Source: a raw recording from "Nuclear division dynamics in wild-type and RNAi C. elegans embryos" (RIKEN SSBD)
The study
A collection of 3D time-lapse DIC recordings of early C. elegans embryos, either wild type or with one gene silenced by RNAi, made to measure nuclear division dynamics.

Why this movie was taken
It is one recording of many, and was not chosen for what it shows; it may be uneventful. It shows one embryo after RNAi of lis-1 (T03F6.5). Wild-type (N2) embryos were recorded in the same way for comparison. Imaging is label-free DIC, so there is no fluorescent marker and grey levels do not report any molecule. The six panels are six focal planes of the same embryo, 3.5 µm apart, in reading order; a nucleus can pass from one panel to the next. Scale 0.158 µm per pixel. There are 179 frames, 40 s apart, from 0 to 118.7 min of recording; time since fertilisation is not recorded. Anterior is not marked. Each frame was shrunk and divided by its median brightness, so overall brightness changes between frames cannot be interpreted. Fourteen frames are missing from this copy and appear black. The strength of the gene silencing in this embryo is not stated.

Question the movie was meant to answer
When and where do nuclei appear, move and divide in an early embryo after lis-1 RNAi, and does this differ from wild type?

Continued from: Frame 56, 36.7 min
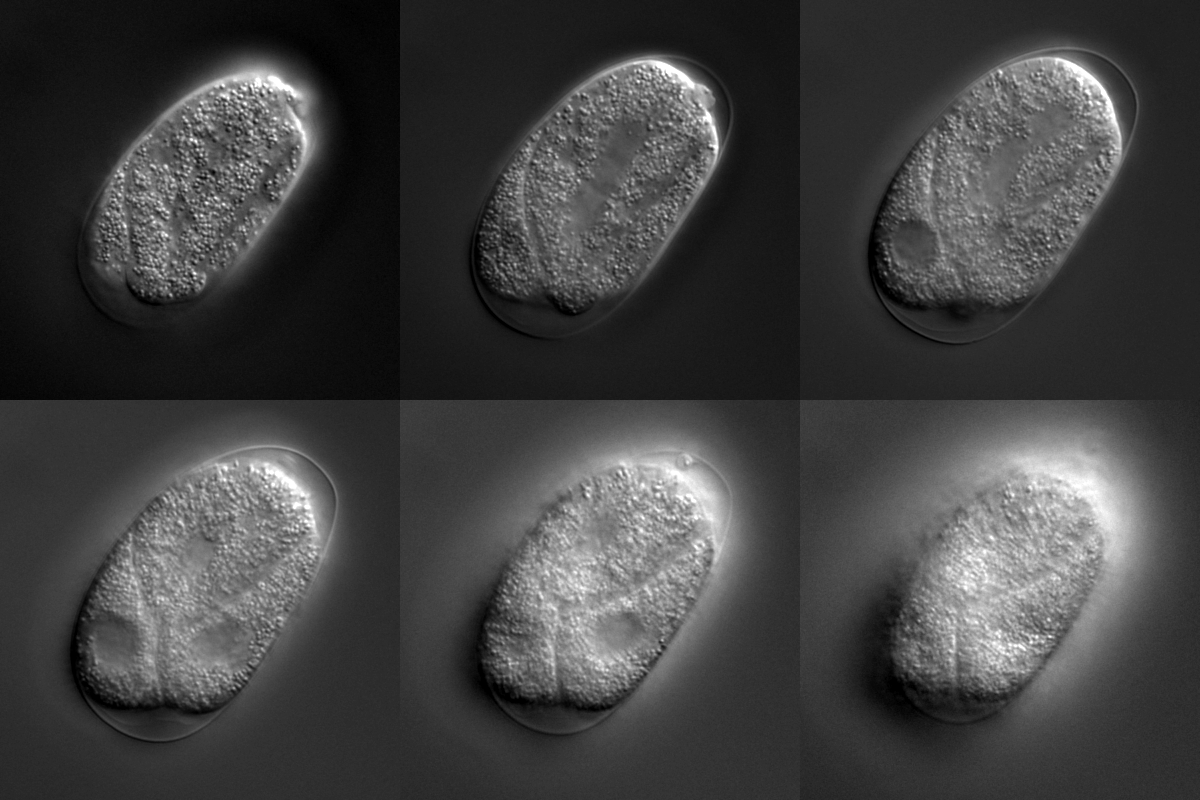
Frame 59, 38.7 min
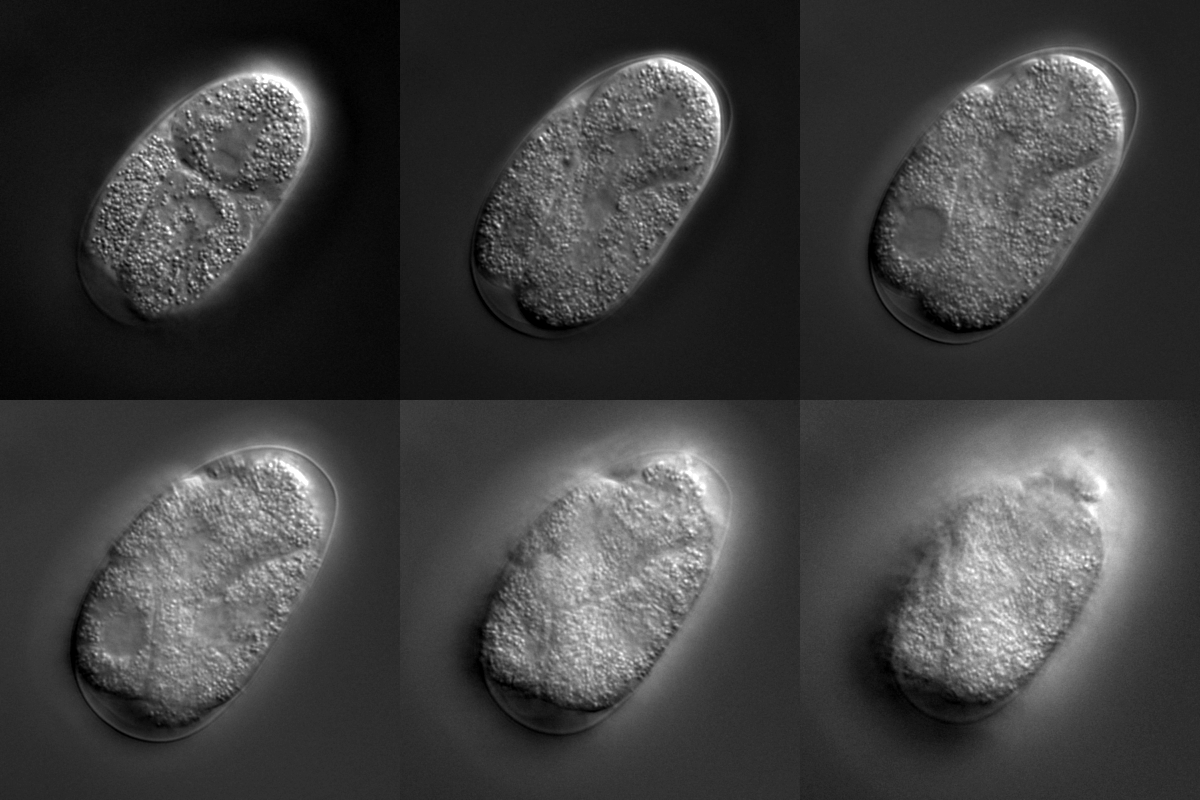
The fused AB cell has gone from anaphase into cytokinesis, so failing its previous division did not stop it assembling a new contractile furrow. By 37.3 min its posterior end pushes toward the posterior pole, perhaps because spindle elongation and cortical contraction displace cytoplasm. An anterior-flank notch appears by 38.0 min, and by 38.7 min a furrow crosses AB in the uppermost plane. Deeper, notches indent the anterior flank but the centre remains open, with granule-poor zones between the halves, so division is not secure; AB's last furrow also looked deep before regressing.

Several granule-poor zones, including a curved one in the posterior half, would fit extra asters or a multipolar spindle from the earlier failure, but one bipolar spindle with re-forming nuclei is possible.

One posterior cell keeps a sharp round nucleus. The other's nucleus fades from the deeper planes between 38.0 and 38.7 min, perhaps EMS entering mitosis before P2 as in wild type, though it may have moved out of focus. The border between these cells also becomes hard to follow, probably from deformation; fusion is not established.

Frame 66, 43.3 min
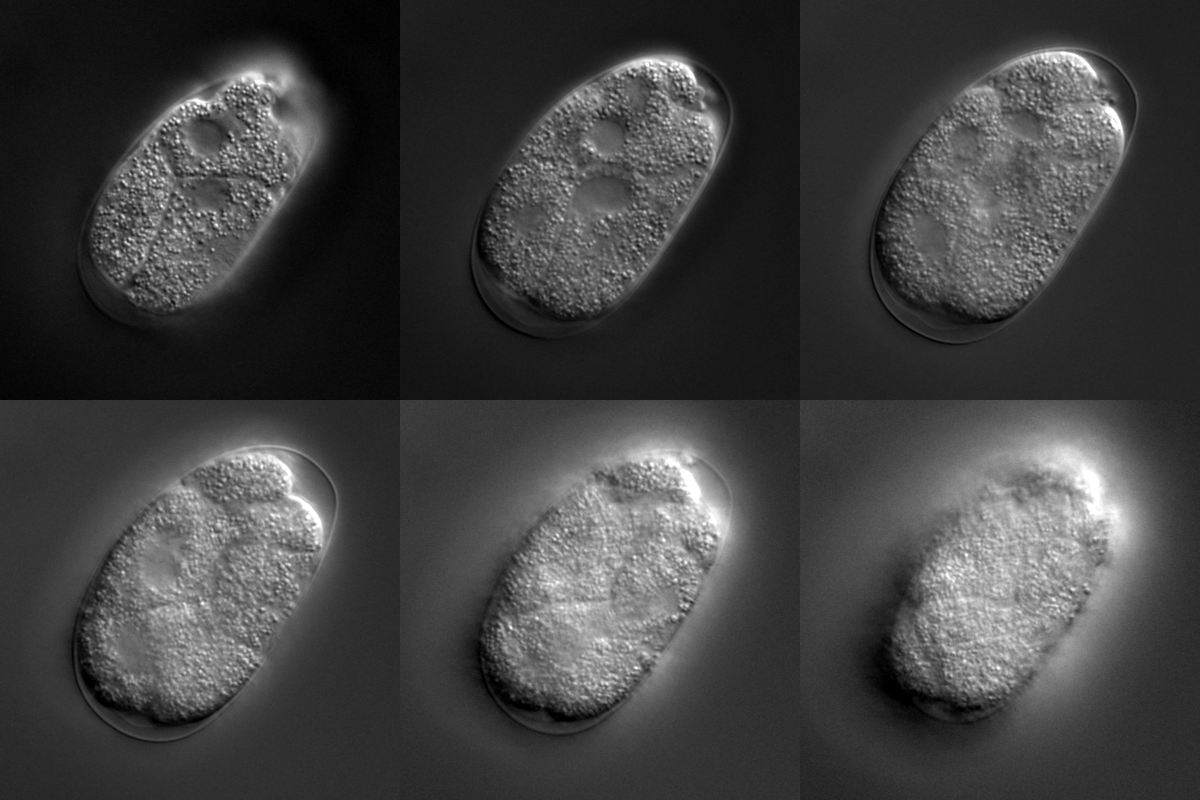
AB's second division leaves three re-formed nuclei rather than two, all back in interphase. One appears in the anterior half by 39.3 min, and the posterior half's granule-poor zone becomes a broader nucleus by about 41–42 min. A third is distinct by 40.0–40.7 min, one to two planes deeper, and at 43.3 min lies about 10 µm from the anterior nucleus. Chromosomes and centrosomes left from the failed cytokinesis could build a multipolar spindle and give this result; two separate spindles are also possible. A boundary still separates the anterior and posterior halves in the uppermost plane, but is less convincing just below, so regression remains possible: AB's first furrow also failed several minutes after ingression.

From 40.0 min AB's anterior end draws back from the shell, and a cleft sets off a granular lobe in the deeper planes. No nucleus can be assigned to the lobe, so it is probably local cortical contraction or an extra furrow.

The posterior cells are entering mitosis. EMS's smooth nuclear area moves toward mid-cell and is lost by about 43 min, and P2's nucleus blurs from about 40.0 min. The transverse line in the deeper planes at 41.3–42.0 min lies along AB's border with these cells, with the third AB nucleus on its anterior side, so it does not show a division. A border cutting off a flank region by 43.3 min may be EMS's own furrow.

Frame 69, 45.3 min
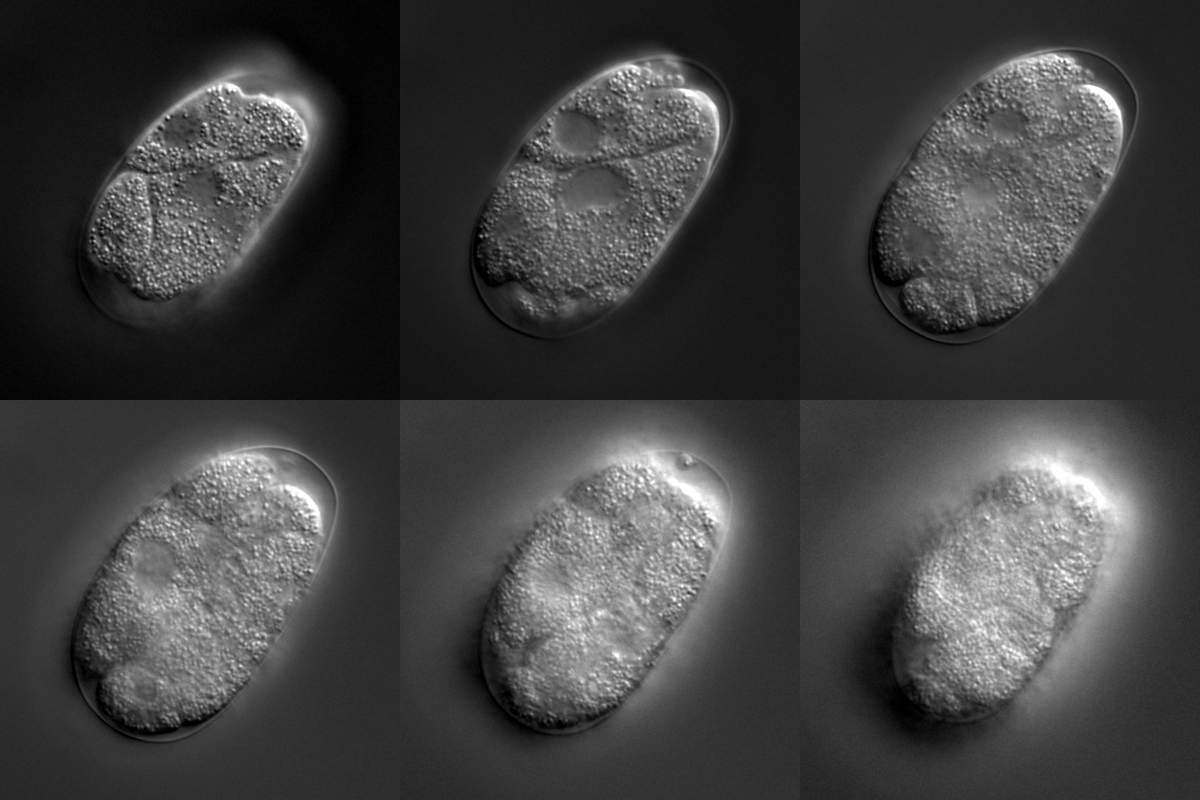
The smaller posterior cell, presumably P2, is probably dividing. Its part along AB's flank shortens and rounds up by 44.7 min, while a notch at the posterior pole deepens and by 45.3 min sets off a small lobe with a faint nucleus-like zone in the middle planes. Mitotic rounding followed by an unequal furrow would produce this, making the lobe a candidate P3 and the flank cell C. P2 dividing after EMS would fit the wild-type order, although a second cleft at the pole leaves the lineage uncertain and local contraction could contribute.

The new AB boundary now looks more secure. It sharpens across the second plane and becomes visible in the third, with intact interphase nuclei on both sides. AB's first furrow was already opening four to five minutes after ingression, whereas this one persists beyond six, so early regression is less likely. The posterior half's nucleus is the larger, perhaps because it holds extra chromosomes. The anterior cleft flattens in the top plane but remains deeper, so that lobe is still unexplained.

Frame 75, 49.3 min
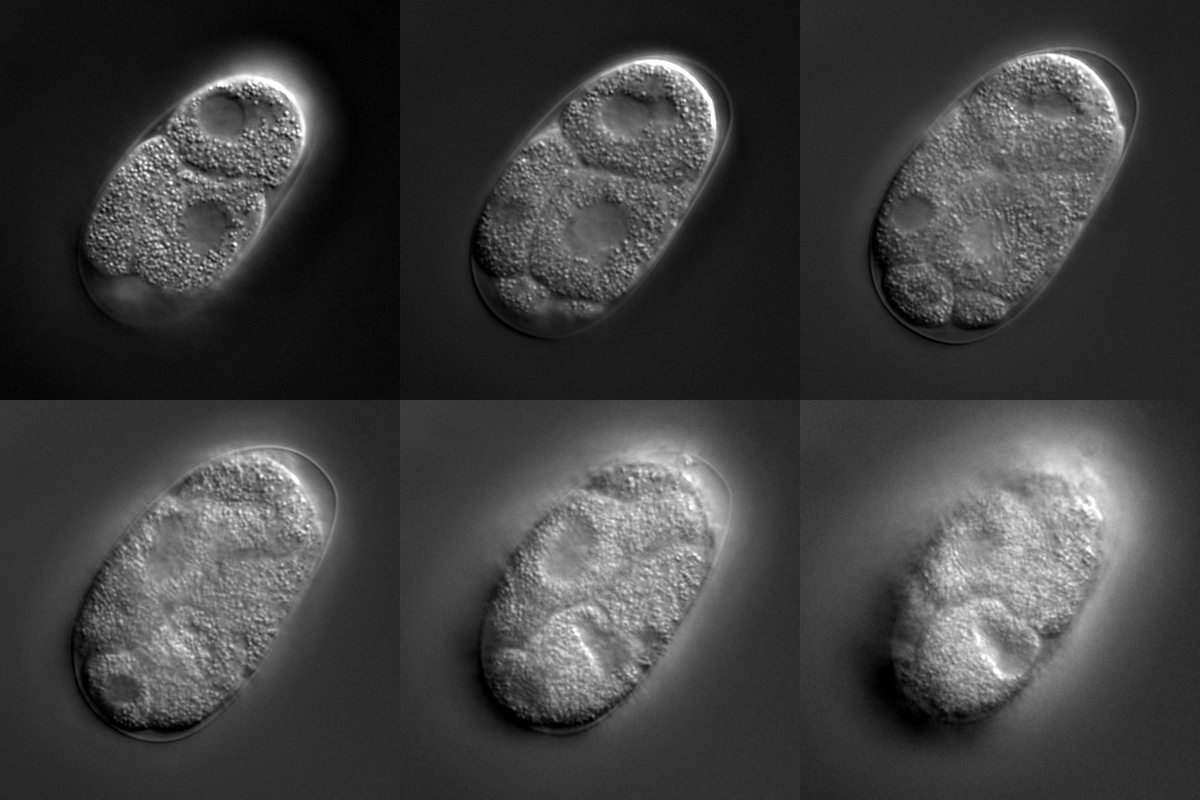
The embryo is mostly back in interphase, and the three AB-derived nuclei are enlarging. All swell and remain smooth-edged, suggesting continued nuclear import without envelope breakdown; the third shifts from the fourth to the fifth plane by about 48 min, lying deeper than its neighbours on the anterior side. By 49.3 min the anterior cell is rounded, and a cleft opens where its border with the posterior half meets the surface. Rising cortical tension before mitosis could explain this, so the second AB cytokinesis now looks stable. The anterior lobe is smoothed away by 48.0 min in the upper planes, favouring transient cortical deformation over a lasting extra cell.

P2's division is better supported: a round nucleus sharpens in the flank cell and another in the small posterior lobe, fitting C and P3. The flank cell's border fades in the uppermost plane but persists below, so it has not obviously fused with AB. The second polar lobe remains unexplained.

In the deepest planes, a curved boundary sharpens from 46.7 min around a posterior cell, probably an EMS daughter. The granule-free wedge inside it could be its re-forming nucleus pressed to one side, or an intercellular gap.

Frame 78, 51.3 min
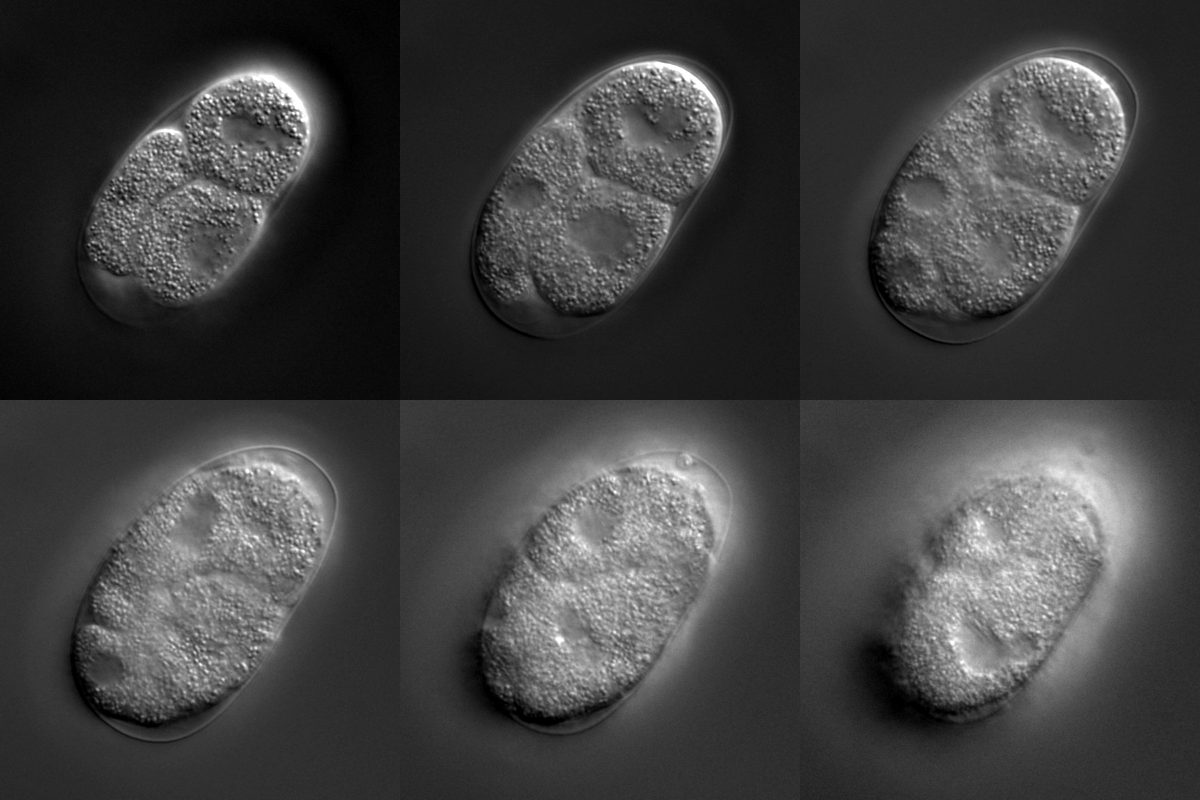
Two of the three AB-derived nuclei, both on the anterior side, enter mitosis together without loss of the boundary to the posterior half. They are round and smooth-edged at 50.0 min. Granules then press into both outlines, and by 51.3 min only ragged clear zones remain, consistent with nuclear envelope breakdown about 17 min after AB's previous one. No border shows between the two zones, so the anterior territory may be one binucleate cell or two closely pressed cells. Shared breakdown would follow from shared cytoplasm, but sister timing could also produce it. The border with the posterior half now reaches sharply into the third plane, so that cytokinesis has held. The posterior half lags slightly: its large nucleus persists, but its edges are softening.

The posterior cells smooth together in the uppermost planes. The second polar lobe vanishes between 49.3 and 50.7 min, so it was probably a transient cortical bulge. The candidate P3 keeps a border around its nucleus in the middle planes, so P2's division still stands. The deep wedge rounds into a broader smooth hollow inside its cell, more like a swelling nucleus than a closing gap.

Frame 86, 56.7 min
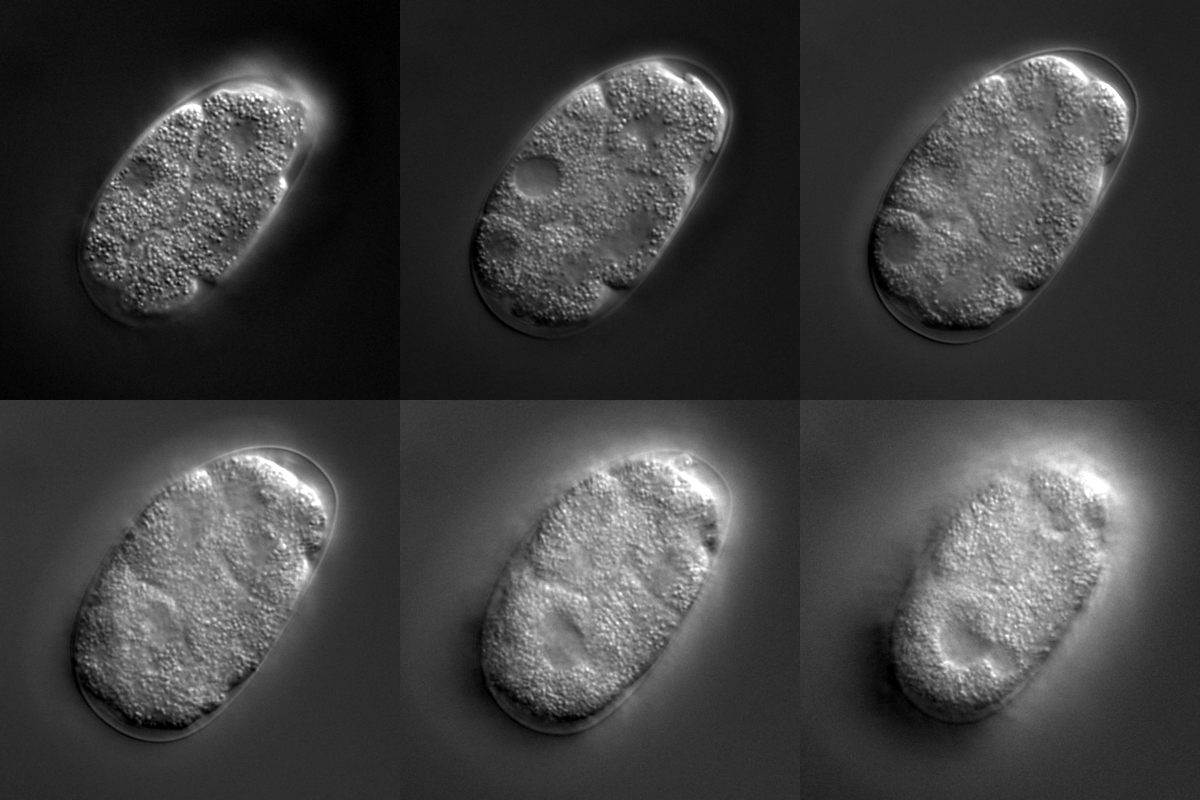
The AB-derived nuclei have gone through mitosis and their cells are now furrowing almost together, about 18 min after AB's previous furrow. The posterior half loses its nuclear outline by about 52–53 min, roughly a minute behind the two anterior nuclei, and broad granule-poor zones fill both territories. Then, between 54.7 and 56.7 min, several notches cut into the anterior end, the flank and the surface near the posterior pole. Three nuclei dividing at once would already call for three furrows. Extra asters, or poor clearing of contractile myosin from polar cortex, could add more: in one-cell embryos dynein normally removes myosin II there (PMC7401816). DIC shows neither spindles nor myosin.

The border between the AB halves is clear through 54.7 min, then hard to follow in the uppermost planes, but it stays visible in the middle ones, so it has held through this mitosis.

The posterior cells stay in interphase, consistent with AB's faster clock. The candidate P3 stays sharply bordered around its round nucleus, which further supports P2's division; the candidate C nucleus enlarges. The deep hollow keeps its size and smooth edge, as an interphase nucleus would.

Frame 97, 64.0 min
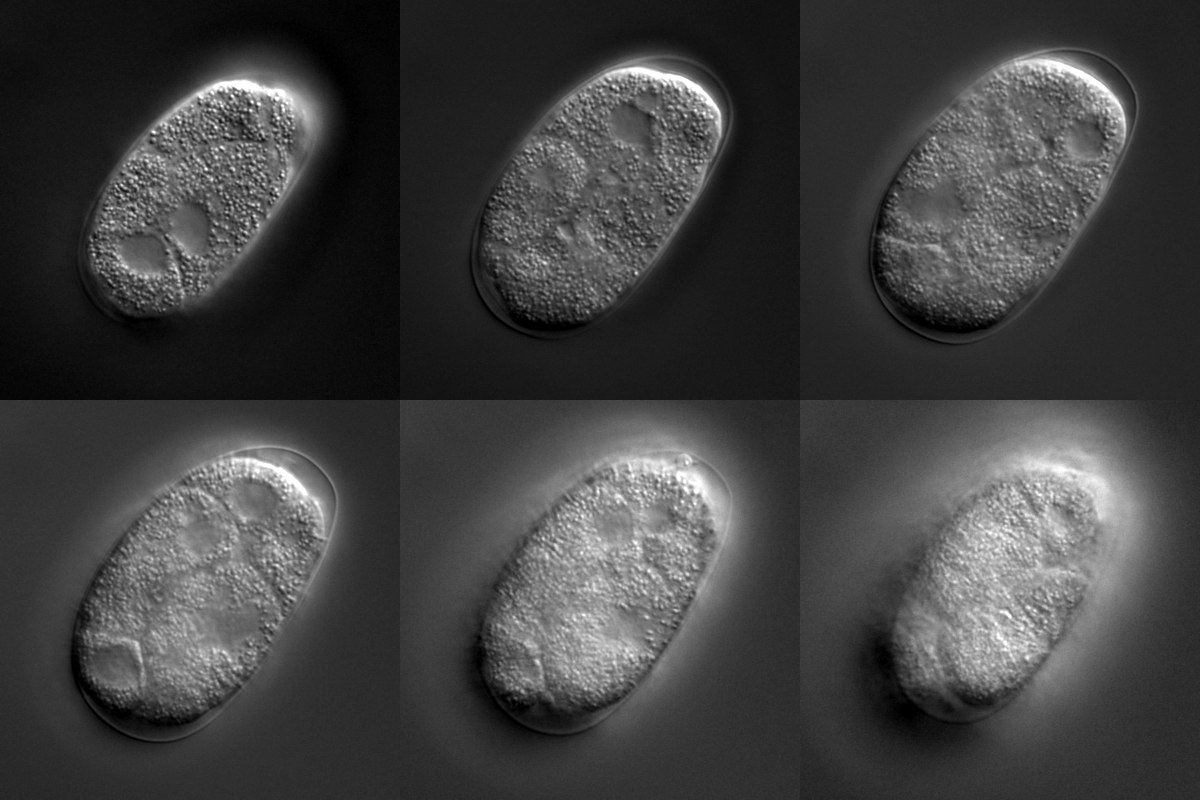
The AB-derived cells leave mitosis with six traceable nuclei, twice the three that entered. At 58.0–59.4 min several borders partition the uppermost plane, so some furrows did ingress. Round nuclei then appear and swell through 64.0 min: two flank a border near the posterior pole, and four lie at different depths in the anterior half. Three nuclei each giving two would account for this, so a further multipolar division is not required; the surplus fits the odd nucleus from AB's previous mitosis, though lineage is unproven. The anterior notches smooth out and several upper borders fade by 64.0 min; interphase relaxation explains the smoothing, but some furrows may be regressing again.

The candidate C cell is probably starting mitosis, because its nucleus enlarges until 61.4 min and then becomes ragged. The candidate P3 nucleus stays distinct inside a sharp, angular border, consistent with its slower clock. The deep hollow is probably a nucleus: it leaves the deepest plane after about 57 min, moves two planes inward along the flank by 63 min and then turns ragged, as others do at envelope breakdown. Its cell is probably an EMS daughter entering mitosis.

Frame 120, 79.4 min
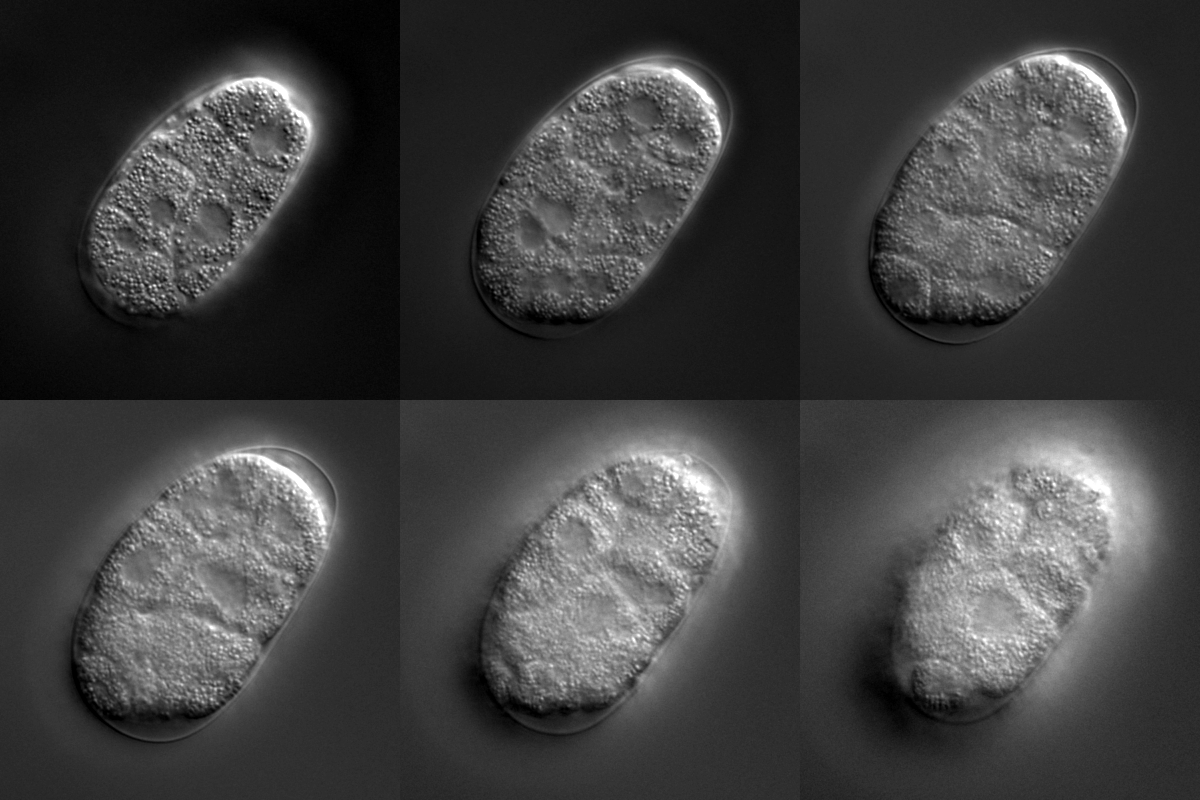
The embryo has run two staggered waves of division, posterior cells first and AB-derived cells second. At 66.7–69.4 min furrows notch both flanks and partition the posterior part, mostly in the middle and deep planes, while the large upper nuclei stay smooth-edged. This fits division of EMS descendants and perhaps the candidate C. The cell that held the deep hollow probably divides in this wave, because the hollow gives way to two small smooth nuclei in the deepest two planes by about 70 min. The AB-derived cells then round up, opening clefts by 72.0 min, and lose several large nuclei by 76.7 min as new notches cut the anterior end. By 79.4 min the notches relax and many smaller nuclei occupy the upper planes, probably newly re-formed. The roughly 20 min since the last AB furrows is a little longer than the previous 18 min.

The nuclei differ in size, which could reflect uneven chromosome content or staggered timing. The two deep nuclei enlarge from 74.0 min and stay smooth while AB's descendants divide, so both cells are in interphase; they are probably sisters, and the second has shifted to the fourth plane by about 76 min. The candidate P3 nucleus is lost around 69.4 min; a small bordered cell later at the pole could be P3 or its daughter, so its division remains unproven.

